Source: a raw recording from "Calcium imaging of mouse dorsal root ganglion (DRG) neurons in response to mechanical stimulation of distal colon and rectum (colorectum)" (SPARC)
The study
The authors image dorsal root ganglia (DRG) ex vivo, still connected to the colorectum, to characterise how colorectal sensory neurons respond to mechanical and chemical stimuli and where they lie in thoracolumbar and lumbosacral ganglia.

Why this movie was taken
It is one of many recordings collected across ganglia, mice and stimuli, not chosen for what it shows. It shows the L5 DRG of a male mouse, 20 weeks, zymosan group. VGLUT2 sensory neurons express GCaMP6f (brighter when calcium rises). The stimulus, read from the file name, is probably graded colorectal distension (15 to 60 mmHg steps); onset times are not recorded. Only a small share of a ganglion's neurons serve the colon. Top: widefield fluorescence, reduced in size. Bottom: same field, aligned, each spot's rise over baseline relative to its surroundings (black none, white 4%), lightly smoothed; it hides field-wide changes, and focus shifts, movement or debris can light it up. Rings or crescents there during tissue shifts are probably dust on the optics. 175 frames, 0 to about 35 s (timed from this mouse's other recordings), one in 12 of 2100 kept, so brief events can be missed. Scale unknown.

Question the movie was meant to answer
Do any neurons in this ganglion change calcium during the recording, and if so which, when and for how long?

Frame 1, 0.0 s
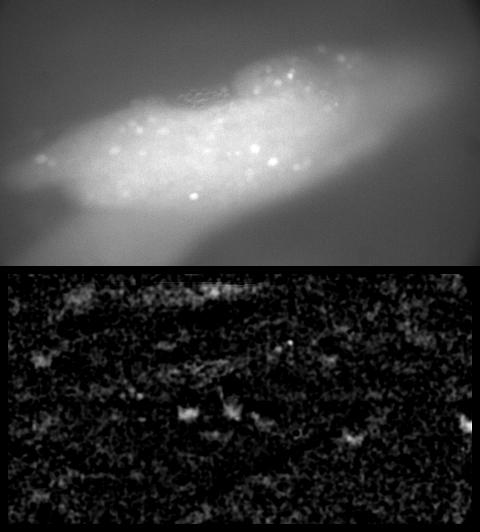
This L5 dorsal root ganglion houses sensory neuron cell bodies, each sending one axon branch to the periphery and another to the spinal cord. In the stretch-sensitive neurons serving the colon, distension is known to open mechanically gated channels in the gut-wall endings. Spikes then travel to the ganglion and invade the soma, where voltage-gated channels admit calcium and GCaMP6f brightens. The glutamatergic VGLUT2 neurons carry the reporter, and the probable stepped distension asks which of them are colonic and at what pressure they fire. Intracolonic zymosan sensitises such afferents in other mouse work, so low thresholds are possible here, but most L5 neurons supply other targets and should stay quiet.

At the start, the ganglion looks mostly at rest: a few dozen somata stand out from the diffuse glow of deeper neurons and fibres, including a group in the bulging lobe. Their brightness may reflect more reporter, shallow position or higher resting calcium; one frame cannot separate these. Two or three small spots in the rise map match somata in the lobe and one in the opposite half, so slight activity is possible, though a focus offset would look similar. The broader patches match no distinct soma, and one lies outside the ganglion, so they are probably not neuronal.

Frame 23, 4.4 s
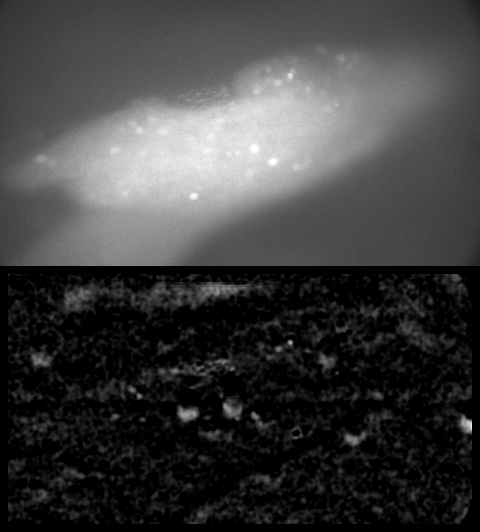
No neuron fires a clear calcium transient over these 4.4 s, so the ganglion looks quiet, and any distension has either not begun or is below the threshold of the neurons in focus. The small rises over two somata in the lobe and a pair in the opposite half never climb. They sag slowly: the two lobe somata lose about 1.3% of their fluorescence while the whole ganglion loses about 0.9%, so most of the decline is shared, as bleaching would produce. Calcium left over from earlier firing is not excluded, because somata in other recordings of this same ganglion took 10 to 20 s to fade. But the same somata show the same faint start in its second distension recording, which fits a repeatable optical offset better than firing.

The broader patches keep their places and crescent-like shapes, including those outside the ganglion, which strengthens the non-neuronal reading; dust is probable. This stretch therefore serves as a resting reference, although field-wide calcium changes and very brief events could escape it.

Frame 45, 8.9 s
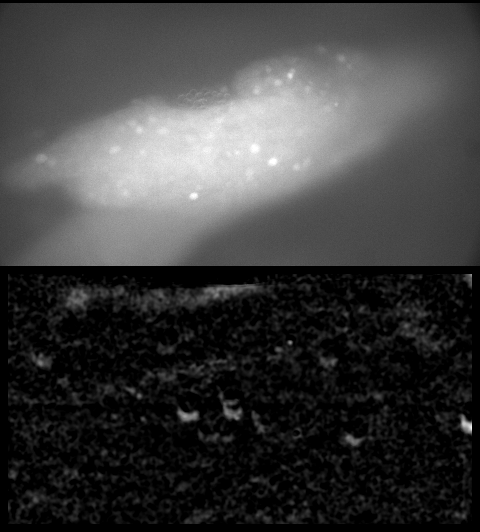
The ganglion makes an abrupt shift between about 5.2 and 6.6 s, by roughly half a soma's width, then creeps slightly through 8.9 s; no soma switches on with it. The stimulus probably starts here: this ganglion's second distension recording shifts the same way at the same time, its flow recordings also move near 5 s, and inflating the colon would pull on the attached nerve. Silence at a first, low step is unsurprising. In comparable ex vivo recordings only 7 of 791 colorectal afferents lay in L5, all of them high-threshold (PMC6513768), so the ganglion may hold few or no neurons able to answer.

The faint rises over the two lobe somata and the pair in the opposite half weaken slowly over these seconds, without any preceding peak. A slow return of resting calcium is possible, but the same somata fade alike in the second distension recording, so bleaching and a changing focus as the tissue moves are likelier. The patches away from somata narrow into sharper crescents during this shift, as expected if tissue is sliding beneath fixed dust rather than neurons responding.

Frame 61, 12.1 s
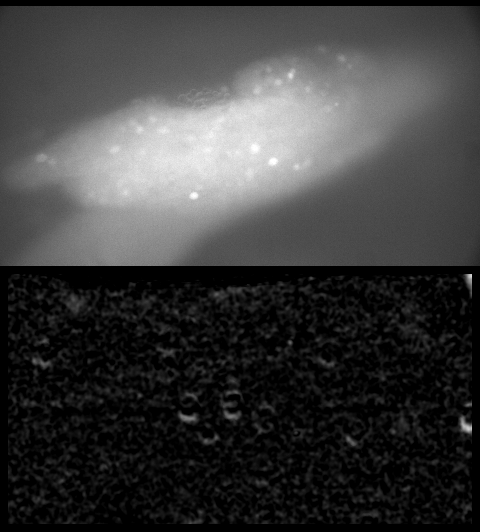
No neuron switches on through 12.1 s, but the ganglion moves a second time. After only slow creep since the first shift, the tissue steps again from about 11.3 s, in the same direction and again by roughly half a soma's width. The crescents away from somata open into paired arcs in the same step, and the band along the field margin fades, as expected when tissue slides beneath fixed dust. Several somata in the half opposite the lobe look slightly crisper, so focus changed too.

This step comes about 6 s after the first and recurs at the same time in the ganglion's second distension recording, but its flow recordings lack it. A second pressure step pulling on the ganglion through its nerve is therefore the likely cause; a colonic contraction or settling would hardly keep such timing. If the colon was stretched further here, no afferent in focus has visibly responded yet. The faint rises in the lobe and the opposite pair shrink further toward background, leaving little support for ongoing firing there. One dim soma near the margin opposite the lobe lifts by about 0.5% with the shift, too little to separate from refocusing.

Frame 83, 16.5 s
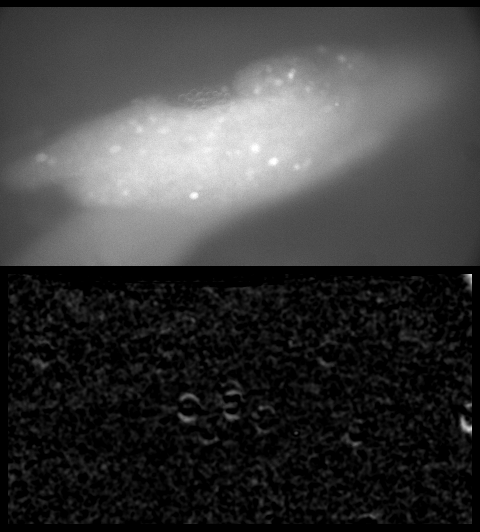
The ganglion's neurons stay silent through 16.5 s, about five seconds after the second shift began. Stretch afferents recorded elsewhere fire as pressure rises or is held, and a neuron in an L6 ganglion of this dataset brightens in four bouts about 6 s apart during distension, the same spacing as these shifts. Nothing like that happens here. The likeliest reasons are that the pressure is still below threshold, since the few known L5 colorectal afferents are all high-threshold (PMC6513768), or that no responsive neuron is in view. A few isolated spikes could also go unseen, because each adds little calcium and the glow of out-of-focus tissue dilutes it.

The ganglion does not spring back: the paired arcs persist with only small changes, so the tissue settled in a new position rather than twitching with a brief colonic contraction. The last weak spot over a bright lobe soma fades into background. The dim soma near the margin opposite the lobe holds its rise of about half a percent without peak or decay. A pinpoint over a soma near the lower margin flickers but is much smaller than the cell, so it is poor evidence of a calcium rise filling the soma.

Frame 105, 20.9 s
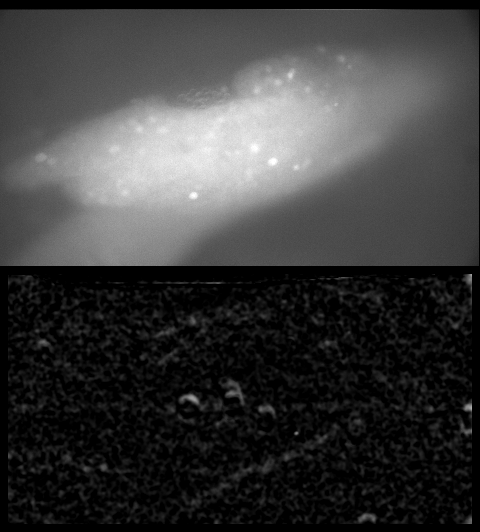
The ganglion moves a third time, but no neuron produces a clear calcium transient. Most of the step falls near 18 s, within a few tenths of a second, and the tissue then largely stays there. The paired arcs collapse to mainly their upper halves, and a faint line appears along the ganglion's lower margin, where even a slight change of edge position or focus alters brightness. The step follows the second by about 6.5 s and again matches the second distension recording, so a third pressure step tugging the attached nerve is the likely cause.

One or two dim somata near the margin opposite the lobe climb another notch with this step and hold it. A graded stretch afferent could behave this way. However, other somata at that end of the ganglion gain contrast together while those in the lobe lose it, so the ganglion is probably tilting through focus. The pinpoint over the soma near the lower margin is steadier now as that cell sharpens, yet still far smaller than the cell, which argues against cytosolic calcium. The brightest somata hold steady, so no colonic afferent can be identified confidently.

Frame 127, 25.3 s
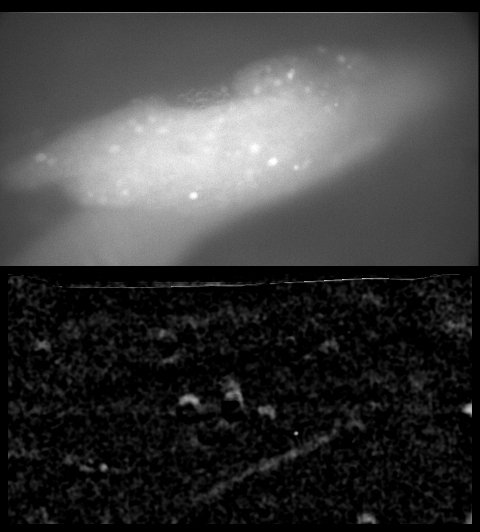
The ganglion moves a fourth time, and one dim soma near the margin opposite the lobe becomes the best, though still weak, candidate for a calcium rise. The tissue stays fairly steady until about 24.1 s, then steps by 24.5 s and holds. Four steps about 6 s apart match the four pressures, each held for 5 s, used in this preparation elsewhere (PMC6513768), so this is probably the highest pressure. In the same step, the line along the ganglion's lower margin strengthens, the fixed-dust arcs change shape, and that soma's faint rise sharpens into a compact, roughly cell-sized spot that persists at 25.3 s.

A stretch-sensitive colonic afferent firing harder at each pressure could climb in steps like this. However, the ganglion edge and the pinpoint over the soma near the lower margin brighten together with it, and neighbouring somata at that end gain contrast too, so a change in focus or position explains them all more simply. The rise is also only a small percentage, and the brightest somata and those in the lobe show no clear transient, so broad recruitment of neurons in focus is unsupported.

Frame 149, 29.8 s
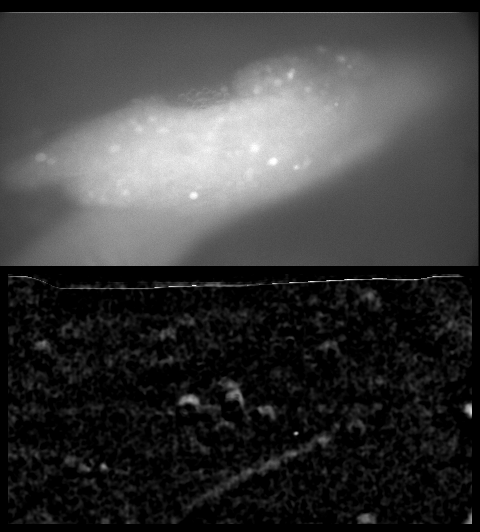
No new neuron switches on between 25.3 and 29.8 s, and the ganglion mostly holds the position it took at the fourth shift. The candidate soma near the margin opposite the lobe stays faintly raised for most of this stretch and looks slightly smaller and dimmer by 29.8 s, though that dip is hardly larger than its flicker.

A slowly adapting colonic afferent under held pressure can fire for many seconds and keep calcium raised, so this plateau alone does not exclude a response. Yet the soma shows no clear peak followed by decay, the line along the ganglion's edge persists with it, and the same soma climbs in the same steps in the second distension recording, as do its neighbours. A lasting change in focus or position, repeated with each tug, remains the simpler explanation. The brightest somata and the lobe group stay steady. If the highest distension step is being held now, as the timing suggests, it has not visibly recruited them, and most probably supply targets other than the colon.

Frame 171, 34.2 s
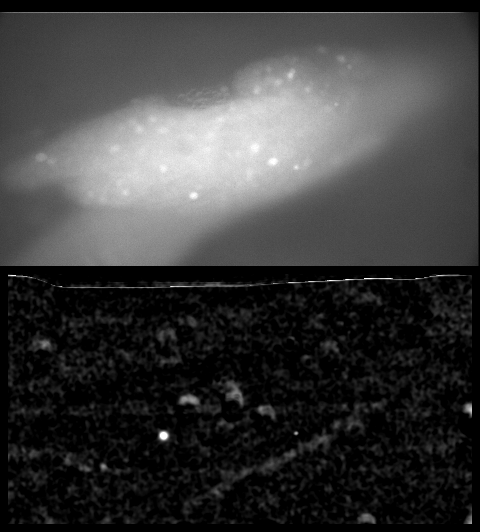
One neuron now fires: a soma in the middle of the ganglion body, indistinguishable from the surrounding glow until 32.0 s, begins to brighten by 32.2 s, climbs for about 1.2 s and stays bright through 34.2 s. The raw fluorescence there gains nearly 5%, glow included, and fills a round spot as sharply bounded as the bright somata in focus. The dust arcs and the ganglion's edge barely change as it appears, so a focus shift is unlikely. This is the first convincing calcium transient here.

A climb over about a second and a plateau without visible decay suggest a train of spikes, each adding calcium, rather than a single spike. Recruitment by rising pressure fits poorly: the neuron starts nearly 8 s after the fourth shift, probably after a 5 s step should have ended. It also stays silent in the second distension recording, which repeats the same shifts, although that may be at a slightly different depth. Other neurons of this ganglion brighten for many seconds before any shift in other recordings, so spontaneous firing or another target's input is likelier, and a delayed colonic response cannot be excluded. Its neighbours stay quiet, and the earlier weak candidate near the margin does not respond alongside it.

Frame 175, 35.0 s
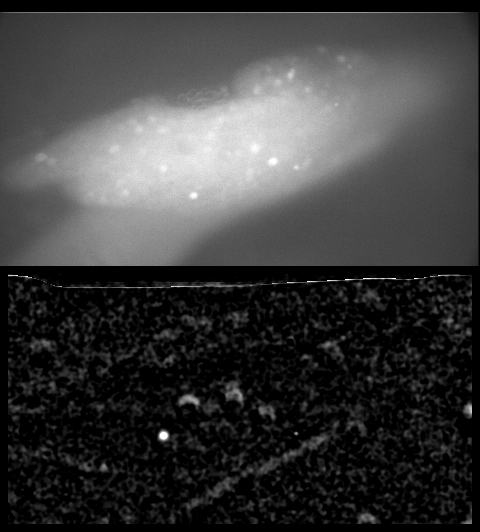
The same single neuron keeps its calcium high to the end of the recording, about 2.8 s after it began to brighten. Its raw fluorescence holds at about 5% above rest with no decline. Continued firing, with calcium entering as fast as pumps and mitochondria clear it, would hold this level. A strong burst followed by slow clearance is also possible: in this dataset one L6 neuron recovers within a second or two of each distension response, whereas a neuron of this ganglion in a flow recording took about 20 s to fade, so the plateau alone cannot tell them apart.

No other soma joins it, and the dust arcs and ganglion edge hold their places, so movement still does not explain the signal. The movie therefore shows one convincing responder, starting between 32.0 and 32.2 s, with its full duration cut off. Without stimulus timing or the recovery phase its cause stays open, but a start that matches none of the four shifts favours spontaneous activity over a direct response to a pressure step.

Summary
Neurons in this dorsal root ganglion carry signals from peripheral targets to the spinal cord. When spikes invade a soma, voltage-gated channels admit calcium and GCaMP6f brightens. Distension is known to drive colonic afferents this way, but few lie in L5: 7 of 791 in comparable recordings, all high-threshold (PMC6513768).

Here the VGLUT2 neurons in focus stayed mostly quiet. Faint rises over a few somata at 0 s faded by about 12 s without a peak, so they were probably focus offset or bleaching. The ganglion shifted four times, from about 5.2, 11.3, 18 and 24.1 s, probably tugged through its nerve by successive pressure steps, and no neuron clearly fired with any shift. A dim soma near the margin opposite the lobe rose weakly in steps with the shifts from about 11.9 s, but refocusing explains it better. From 32.2 s, one previously indistinct soma in the ganglion body brightened over about 1.2 s and stayed bright to 35.0 s. Repeated firing, or a strong burst with slow calcium clearance, would produce this.

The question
Partly answered. One neuron shows a convincing calcium rise, starting between 32.0 and 32.2 s and lasting at least 2.8 s, until the recording ends. At 29.8 s its soma cannot be told from the surrounding glow; at 35.0 s its raw fluorescence is about 5% higher, glow included, and fills a cell-sized spot, while the dust arcs and ganglion edge barely differ. The weak candidate near the margin (16.5, 20.9 and 29.8 s) remains unconvincing. Full duration and cause are unknown, because recovery was not recorded and stimulus times are missing, and the glow hides the true amplitude. Small, brief, deep or field-wide responses could have been missed.

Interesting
1. The responder was nearly invisible at rest, while the brightest somata stayed steady. Once active it was as sharp as the in-focus somata, so great depth is unlikely; low resting calcium or little reporter could explain it, and choosing cells by resting brightness would miss it. A calcium-independent co-label would separate these.

2. It fired without visible neighbours. Colonic inflammation in mice increases gap-junction coupling between glia and, more rarely, coupling between neurons in the ganglion (PMC4602093); this event gives no sign of coupled firing. Zymosan hypersensitivity has been described as noninflammatory (PMC3477568), so little coupling may be expected. Confidence is low, from one event. Comparing co-activation in zymosan and control ganglia, with and without gap-junction block, would test it.

3. The ganglion moved in four steps about 6 s apart, and its second distension recording repeats them almost exactly, whereas its flow recordings show one small shift near 5 s that later reverses. An L6 neuron in this dataset fires four times at the same spacing during distension. Tissue movement may therefore mark the unrecorded stimulus times. On that clock the responder fired nearly 8 s after the last step, and it stayed silent in the repeat, so it looks more spontaneous than pressure-driven. This is a guess. Synchronised pressure recording, repeated ramps and retrograde colonic labelling would test it.

